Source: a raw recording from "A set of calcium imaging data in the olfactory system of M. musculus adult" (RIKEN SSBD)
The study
In vivo two-photon GCaMP imaging of the adult mouse olfactory system (sensory neurons, their glomerular terminals, mitral/tufted cells), comparing activity during nasal airflow and during odors at several dilutions.

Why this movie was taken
It is one trial of a concentration series that includes blank, acetophenone-mixture and guaiacol-mixture trials. A living, tracheotomized mouse received a mixture containing guaiacol, 1:100 (name and dilution inferred from the file label; proportions unknown), under artificial sniffing, one cycle per 0.6 s (inferred). GCaMP3 reports calcium in mitral/tufted cells, inferred to be dendrites in glomeruli. Both panels show the same 509 x 24 µm strip, 0.66 µm per pixel, enlarged 3x. Top: fluorescence, gray, fixed contrast, lightly smoothed. Bottom: dF/F against the 48-53 s mean, 4 µm blur: black no change, red +30%, yellow +80%, white +150% or more, blue -25%, cyan -50%. Frames are 0.106 s apart, each the mean of 3 scans, covering 48.0-69.8 s of a 73 s recording. Stimulus times are not recorded; odor onset near 55 s is inferred from sampled trials. No motion or bleaching correction; detector offset not subtracted.

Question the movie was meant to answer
Does fluorescence along the strip change around the odor period, and if so where, when and in which direction?

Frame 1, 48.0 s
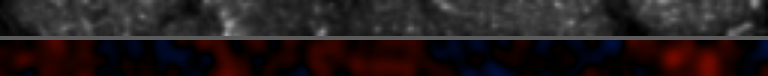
The strip probably crosses several glomeruli of the olfactory bulb, where axons of sensory neurons expressing the same odorant receptor converge and release glutamate onto the apical dendrites of mitral and tufted cells. Those dendrites carry the GCaMP3, so the signal reports calcium entering the bulb's output neurons, through glutamate receptors and voltage-gated channels, rather than the receptor input itself. Periglomerular and short-axon cells shape this response and can suppress it, so an odor may raise calcium in some glomeruli and lower it in others. Because olfactory sensory neurons can also respond to airflow pressure, artificial sniffing alone can drive the network, and the experiment asks what a fairly concentrated guaiacol mixture adds to that drive.

Now, about 7 s before the inferred odor onset, the dendrites are near rest. Granular neuropil, with brighter spots that are probably dendritic branches, is interrupted by dark gaps that may be glomerular borders or vessels. Calcium departs only weakly from baseline, with the clearest rise, no more than about 15%, in two small patches of the neuropil beyond the widest gap. These could be spontaneous or sniff-driven activity, but a single frame of dim GCaMP3 cannot exclude noise or slight tissue movement.

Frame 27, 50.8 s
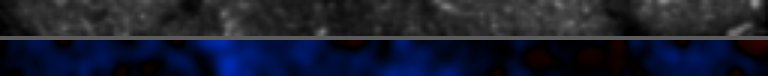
The dendrites are already driven rhythmically: along the strip their calcium rises and falls once every 0.6 s, the inferred artificial sniff, with no lasting trend. The broad dip now, about -8% in the bright process cluster and its neuropil, is simply the latest trough, like those at 48.3, 49.0, 49.6 and 50.1 s. At 49.2 and 49.8 s that tissue crested at 10-13%, while neuropil across the adjacent gap stayed within a few percent of baseline.

Such regular cycles suggest that airflow excites sensory neurons at every sniff and that their glomeruli pass this on to mitral/tufted dendrites; receptor input to the bulb locks to the sniff rhythm in other mice (PMC7378796). The cluster swings about twice as far as most other tissue, so its receptors may be more sensitive to airflow or to traces in the carrier air. A blank trial of the same strip shows the same rhythm, so it needs no added odor. Sideways movement is far too small to explain it, although a focus change at each sniff remains possible. The two patches noted at 48.0 s faded, so they were not sustained activity. An odor response must exceed these swings.

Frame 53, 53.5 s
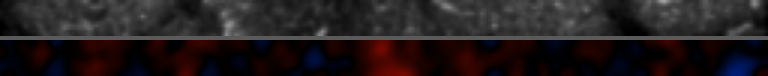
The mitral/tufted dendrites stay in their sniff-driven pre-odor state, with calcium cycling every 0.6 s but not climbing. The bright cluster and the neuropil beside it, together about 85 µm wide, crest near 10% at 52.1 s, fall to about -11% at 53.1 s and are at baseline now. Their shared swing and fairly abrupt edges fit one glomerulus, where dendrites receive common receptor input and are coupled to each other, so the unit is probably narrower than the whole 150 µm that rose at 49.8 s. Now the dimmer neuropil next to it is about 8% above baseline, up to 14% in places, while the cluster's own crest, at 53.4 s, reached only about 4%.

The strip keeps nearly the same phase throughout, with crests in neighbouring territories falling within about a frame of one another. What varies is the size of each crest from sniff to sniff and from territory to territory, as expected if receptor drive is uneven, or if spontaneous firing and local inhibition add to it. Strip-wide dips could partly come from focus shifts at each sniff, but these differing local amplitudes are harder to explain that way.

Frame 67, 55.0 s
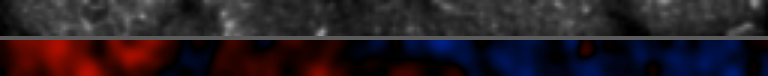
The strip's first stretch of neuropil may be starting to respond, but one frame cannot establish an odor response. Its mitral/tufted dendrites rise about 12%, up to 20% in places, across roughly 100 µm at 55.0 s, against about 10% at the 54.0 s sniff crest and near baseline between. The bright-cluster unit is only about 5% up, and the tissue beyond lies slightly below baseline. A local rise of this kind would fit one or two glomeruli whose receptors bind a component of the mixture, and 55 s is the inferred onset; it is still barely larger than the sniff-locked swings. The mild decrease elsewhere resembles earlier troughs, so it is not yet evidence of inhibition.

The cluster unit shows what the ordinary rhythm looks like: about -11% at 53.7 s, +11% at 54.0 s and slightly below baseline by 54.2 s. GCaMP3 smooths fast calcium changes, so the dendrites' firing is probably modulated more sharply within each sniff than these small swings suggest. A true odor response should persist or grow across sniffs.

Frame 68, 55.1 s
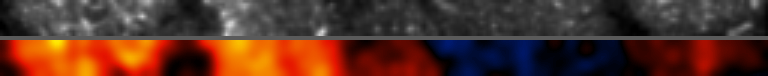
The mitral/tufted dendrites of two neighbouring territories now become strongly active together, the first clear candidate for an odor response. In about 0.1 s the first stretch climbs from 12% to roughly 45% above baseline, and the bright-cluster unit jumps from 5% to about 45%, several times any earlier sniff crest. The gap between them stays near baseline, which suggests separate glomeruli.

So steep and uniform a rise within each unit suggests that receptor axons released glutamate synchronously, probably amplified by tufted-cell bursting and coupling among dendrites of the same glomerulus. The two territories may have different causes. In a blank trial the first stretch makes a similar jump, to about 55%, near 55.3 s, so its rise here could be a reaction to the switching of the air valve, or to residue in the line, rather than to guaiacol. The cluster unit stays below 10% at that moment in the blank, so it is the better candidate for odor drive.

Bright processes hold their positions and tissue farther along stays slightly below baseline, which argues against a focus shift. That dip is no deeper than earlier troughs, so lateral inhibition is unproven. Repetition over later sniffs would strengthen the case for odor.

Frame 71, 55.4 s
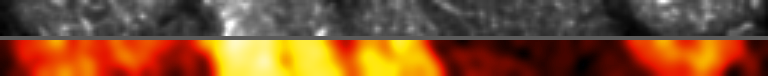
The burst now involves four territories that switch on within one sniff. The first stretch and the bright-cluster unit led together at 55.1 s; one frame later the roughly 60 µm unit beside the cluster and the far-end patch jump from 10-12% to about 40-47%. The cluster unit's mitral/tufted dendrites climb to about 95%, and their neighbour reaches about 70%, whereas the first stretch peaks near 53% at 55.2 s and is already back to about 40%.

A lag of 0.1 s fits glomeruli whose receptors differ in sensitivity to the mixture's components; in other olfactory bulb recordings, onset latency spreads over about 150 ms and is set mainly by the glomerulus (PMC6397951). The first stretch's brief transient has about the same size and decline as the one it makes in a blank trial, so it probably reflects valve switching or residue more than guaiacol. The third unit also rises in the blank, but only to about 25%. The cluster unit and far-end patch hardly do, so their rise is best read as odor response.

The roughly 120 µm between the third unit and the far-end patch only returns from slightly below baseline to slightly above it. That selectivity argues against a strip-wide focus shift, and the earlier dip there gains no support as lateral inhibition.

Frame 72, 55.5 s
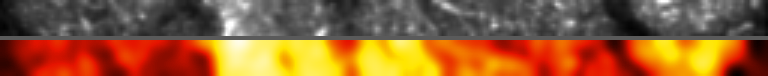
The activity now recruits the neuropil that had stayed quiet: between the third unit and the far-end patch, mitral/tufted dendrites go from about 8% to about 40% in 0.1 s. Visible processes there brighten in place, so calcium entry is more likely than sideways movement. The far-end patch meanwhile reaches about 65%, the third unit 85%, and the cluster unit nearly 100%, while the first stretch sinks to about 27%.

I used that quiet tissue as evidence of selectivity, but it was probably responding late, about 0.4 s after the cluster unit, so the difference is partly one of timing. Weaker or slower receptor input could delay these glomeruli: with the mixture at 1:900 the same tissue trails the cluster by about 0.6 s, as expected if lower concentration takes longer to reach its threshold. Excitation spreading through short-axon and external tufted cells might also recruit them. The rise is many times the 3-6% sniff swings seen there before, and the first stretch falls at the same time, as it also does in a blank trial, so a focus shift is an unlikely explanation.

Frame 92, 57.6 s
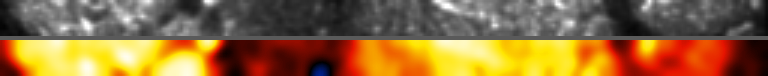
The odor response is now sustained over four sniffs, and most glomeruli pulse with each one. Late-recruited dendrites crest at 100-110% and fall to about 70% every 0.6 s, and the first stretch builds to 100% crests with troughs near 65%. In a blank trial that stretch has sunk to or below baseline by now, so its sustained climb does need odor. A narrow strip beside the cluster joins it, and the far-end patch pulses while slipping from 84% to about 35%. First-stretch crests trail those of the late-recruited tissue by about 0.2 s, although before odor they nearly coincided, so odor has separated the glomeruli in sniff phase.

The bright-cluster unit behaves differently. Its dendrites reach about 100% at 55.6 s, then slide without pulses through 74% at 56.6 s and 27% at 57.3 s to about 10% now, across its 85 µm. Neighbours fall faster than this between sniffs, so the indicator is not limiting: firing probably ramped down, and no longer followed airflow even while calcium was high. The third unit has begun falling too, still pulsing.

Opposite courses argue against focus change or loss of odor. Receptor neurons driven into sustained depolarization or adaptation, or inhibition from active neighbours, could explain the decline.

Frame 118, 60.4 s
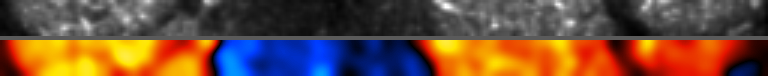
Two glomerular units now switch from excitation to sustained suppression while their neighbours keep pulsing. The bright-cluster unit's mitral/tufted dendrites cross baseline around 58.0 s and sink to about -22%, with -30% or more along the bright processes. The third unit follows almost a second later, losing its pulses as it falls from 44% at 58.1 s to about 13% at 58.6 s, and lies about 9% below baseline now.

Earlier dips lasted part of a sniff, but this one persists for about two seconds with sharp borders and no visible sniff rhythm. Beyond those borders the first stretch still swings between 65% and 100% each sniff, about 0.2 s behind the late-recruited tissue, whose crests decline from 96% to 57%. That argues against focus loss, and a blank trial shows no such suppression.

Baseline includes sniff-driven activity, so the dendrites are losing that drive as well as the odor response. In other mice, some mitral/tufted glomeruli are excited by weaker odor and suppressed by stronger odor, which a model attributes to inhibition between glomeruli (PMC11908152). This cluster fits that pattern, since the mixture at 1:900 keeps it excited at this stage. Receptor neurons silenced by strong stimulation or by receptor antagonism could produce the same fall.

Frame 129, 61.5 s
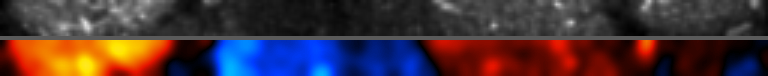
The whole response changes at once, probably because the odor valve closes. In a blank trial the first stretch makes two sharp transients, near 55.3 and 61.3 s, which look like the valve opening and closing 6 s apart; here several territories lose drive from about 61 s.

A unit about 30-35 µm wide, at the first stretch's border with the suppressed cluster, peaks at about 73% at 60.6 s, misses its next sniff pulse and decays to baseline. It had joined half a second after its neighbour at onset, so it is probably a separate glomerulus. The first stretch keeps responding but weakens from 99% crests to about 50%. The late-recruited tissue and far-end patch pulse once more at 61.0 s, to about 50% and 36%, then sink to 16% and 5%, the lowest since odor began. Their crests had already declined sniff by sniff, so adaptation, as well as odor leaving the nose, probably contributes.

The cluster unit stays at about -26% without pulses, and the third unit deepens to about -13%. Before odor the cluster swung about 10% either way with each sniff, more than most tissue; its flatness while sniffing continues supports lost airflow drive, by either inhibition or silenced receptors.

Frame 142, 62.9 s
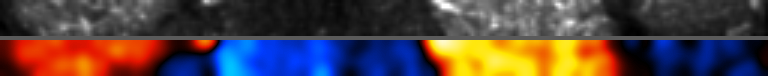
The dendrites of the late-recruited tissue are excited again, in pulses that grow, while the other responding glomeruli lose calcium. Across about 115 µm their crests rise from 40% at 61.8 s to 66% at 62.4 s and about 75% now, with 18% and 35% between them, and more than 100% in the bright processes bordering the third unit. Spacing of 0.6 s means each sniff drives the dendrites harder, although the odor valve probably closed near 61.2 s. The rebound shows that the low trough at 61.5 s did not reflect lasting adaptation or simple odor clearance.

The first stretch sags from crests near 56% to 48%, and the far-end patch settles about 8% below baseline, so a shared focus shift is unlikely. Falling odor concentration could free receptors from block, desensitization or antagonism, or waning neighbours could release inhibition. With the mixture at 1:900 it is the cluster unit that fades during the odor and revives in growing pulses after the valve change, which fits relief from a dose-dependent block, wherever that block sits.

The cluster and third units stay suppressed, and the narrow unit that switched off lies at or just below baseline, apart from one spot.

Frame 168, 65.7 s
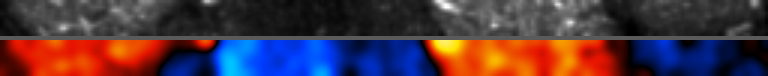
The late-recruited glomerular tissue now holds a strong response that pulses with every sniff instead of continuing to build. Its mitral/tufted dendrites crest at 83-84% at 63.6, 64.2, 64.7 and 65.4 s, and fall to 45-49% between crests and again now. Five troughs 0.6 s apart at nearly constant depth show that airflow renews the excitation each cycle, more than four seconds after the probable valve closing, so odor may still linger in the nose or on the receptors. The growth I described at 62.9 s has therefore levelled off.

The first stretch swings less, with crests falling from about 52% to 37% and troughs from 33% to 26%. Its crests trail those of the late-recruited tissue by about 0.2 s, a third of a cycle, so it is delayed rather than opposed. Different receptor latencies or local inhibition could set this lag; a shared focus shift is unlikely.

The cluster and third units stay suppressed without clear pulses, and the far-end patch remains about 10% below baseline. Sharp borders, and a decline of only about 5% in a blank trial, argue against bleaching alone. Inhibition and silenced receptor input both remain possible.

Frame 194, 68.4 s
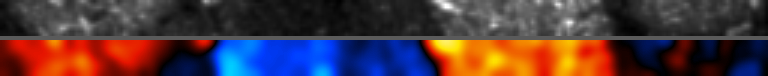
The glomeruli hold the pattern they had reached: mitral/tufted dendrites stay excited in the late-recruited tissue and first stretch, and suppressed between them, about 13 s after the inferred odor onset. The excitation is slowly running down. In the late-recruited tissue, sniff crests shrink steadily from 75% at 66.0 s to 57% at 68.3 s and troughs from 41% to 30%, with one pulse per 0.6 s. The first stretch declines in parallel, to crests near 30% and troughs near 18%, still about 0.2 s behind. Gradual loss of lingering odor, or adaptation to it, would produce this shared decline, and bleaching may add a little.

The cluster unit stays at about -28%, and more than -40% along its bright processes, and the third unit at about -14%, both without pulses or visible recovery. Stable suppression beside pulsing neighbours suggests continuing inhibition or lost receptor drive, which calcium cannot separate. The far-end patch only returns toward baseline, with faint sniff pulses, so it may be regaining some airflow drive rather than responding to odor anew.

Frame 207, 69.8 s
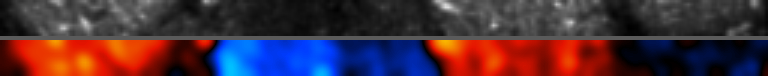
The glomeruli end the movie in a stable split, with mitral/tufted dendrites excited at both flanks of a suppressed middle almost 15 s after the inferred odor onset. The late-recruited tissue still pulses with every sniff: calcium is lowest at 68.6, 69.3 and 69.8 s (26-28%) and rises to about 50% between.

The first stretch dips to about 15% at 68.8 s, when the late-recruited tissue is near its crest, and stands at about 35% now, when that tissue is low, as its sniff-phase lag would produce. Slight tissue tilt could contribute but would not easily yield a lag within each cycle. The far-end patch flickers around and slightly below baseline in small pulses, roughly with its neighbour, and the narrow unit beside the cluster is a few percent above baseline.

The cluster unit stays at about -28% and the third unit at about -13%, without pulses or recovery. Guaiacol exposure was thus followed by both excitation and suppression, but not by a return to baseline here, although the valve probably closed more than eight seconds ago; whether inhibition or silenced receptors sustain the loss remains open.

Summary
In each olfactory bulb glomerulus, axons of sensory neurons sharing one receptor excite mitral/tufted dendrites, while periglomerular and short-axon cells can inhibit them. GCaMP3 reports the resulting dendritic calcium, inferred here to come from several glomeruli. From 48.0 to about 55 s, calcium cycled every 0.6 s, the sniff period, by about 10% either way in the bright-cluster unit and less elsewhere. At 55.1-55.5 s territories switched on in sequence: the first stretch and cluster unit together, the third unit with the far-end patch, then the neuropil between those two. Most then pulsed with every sniff. The cluster unit lost its pulses, slid from about 100%, crossed baseline around 58.0 s and settled near -28%; the third unit followed from 59.0 s, to about -13%. Near 61 s, probably when the odor valve closed, a narrow unit and the far-end patch fell toward baseline and the first stretch weakened. The late-recruited tissue sank to 16% at 61.5 s, then rebounded to sniff crests near 84% at 63.6 s, and both flanks remained excited, but declining, at 69.8 s.

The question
Yes: fluorescence changes around the inferred odor period, in both directions and at different places and times. The frame at 55.0 s is ambiguous, 55.1-55.5 s show the sequential rise, 57.6 s strong but diverging excitation, and 62.9 and 69.8 s lasting excitation flanking a suppressed middle. A blank trial of the same strip has the sniff rhythm and two brief jumps in the first stretch, near 55.3 and 61.3 s, probably valve switching or residue. The first stretch's initial transient is no larger than that, so it cannot be credited to guaiacol; the third unit's blank rise is only about 25%. The sustained excitation and the suppression are absent from the blank and can be attributed to the odor trial with fair confidence. Stimulus times are unrecorded and this is one trial. Bleaching, focus and detector offset make percentages approximate, but opposite changes with sharp borders argue against one shared artifact.

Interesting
The cluster and third units go from strong excitation to suppression lasting to the end, and lose the sniff rhythm. The cluster stays excited through most of the odor period at 1:900, so its response falls at high dose, as in other mitral/tufted glomeruli where inhibition between glomeruli was modelled as the cause (PMC11908152). Silenced or antagonized sensory axons could do the same; I am confident of the switch, not its cause. Imaging calcium in receptor axons and mitral/tufted dendrites together, with GABA receptors blocked, would help separate these.

The late-recruited tissue rebounds after the probable valve closing while the first stretch sags. Falling odor concentration could relieve receptor block, or inhibition from waning neighbours could lift. At 1:900 the cluster unit revives in the same way. The rebound is clear, its explanation a guess; recording valve timing and odor concentration, with varied pulse lengths, would test both.

Odor separates the glomeruli in sniff phase: crests nearly coincide beforehand, but those of the first stretch then trail the late-recruited tissue by about 0.2 s to the end. Confidence in the lag is good, because it repeats over many sniffs; whether receptor latency or local inhibition sets it is unknown. Changing sniff rate, with recorded airflow, would test this.

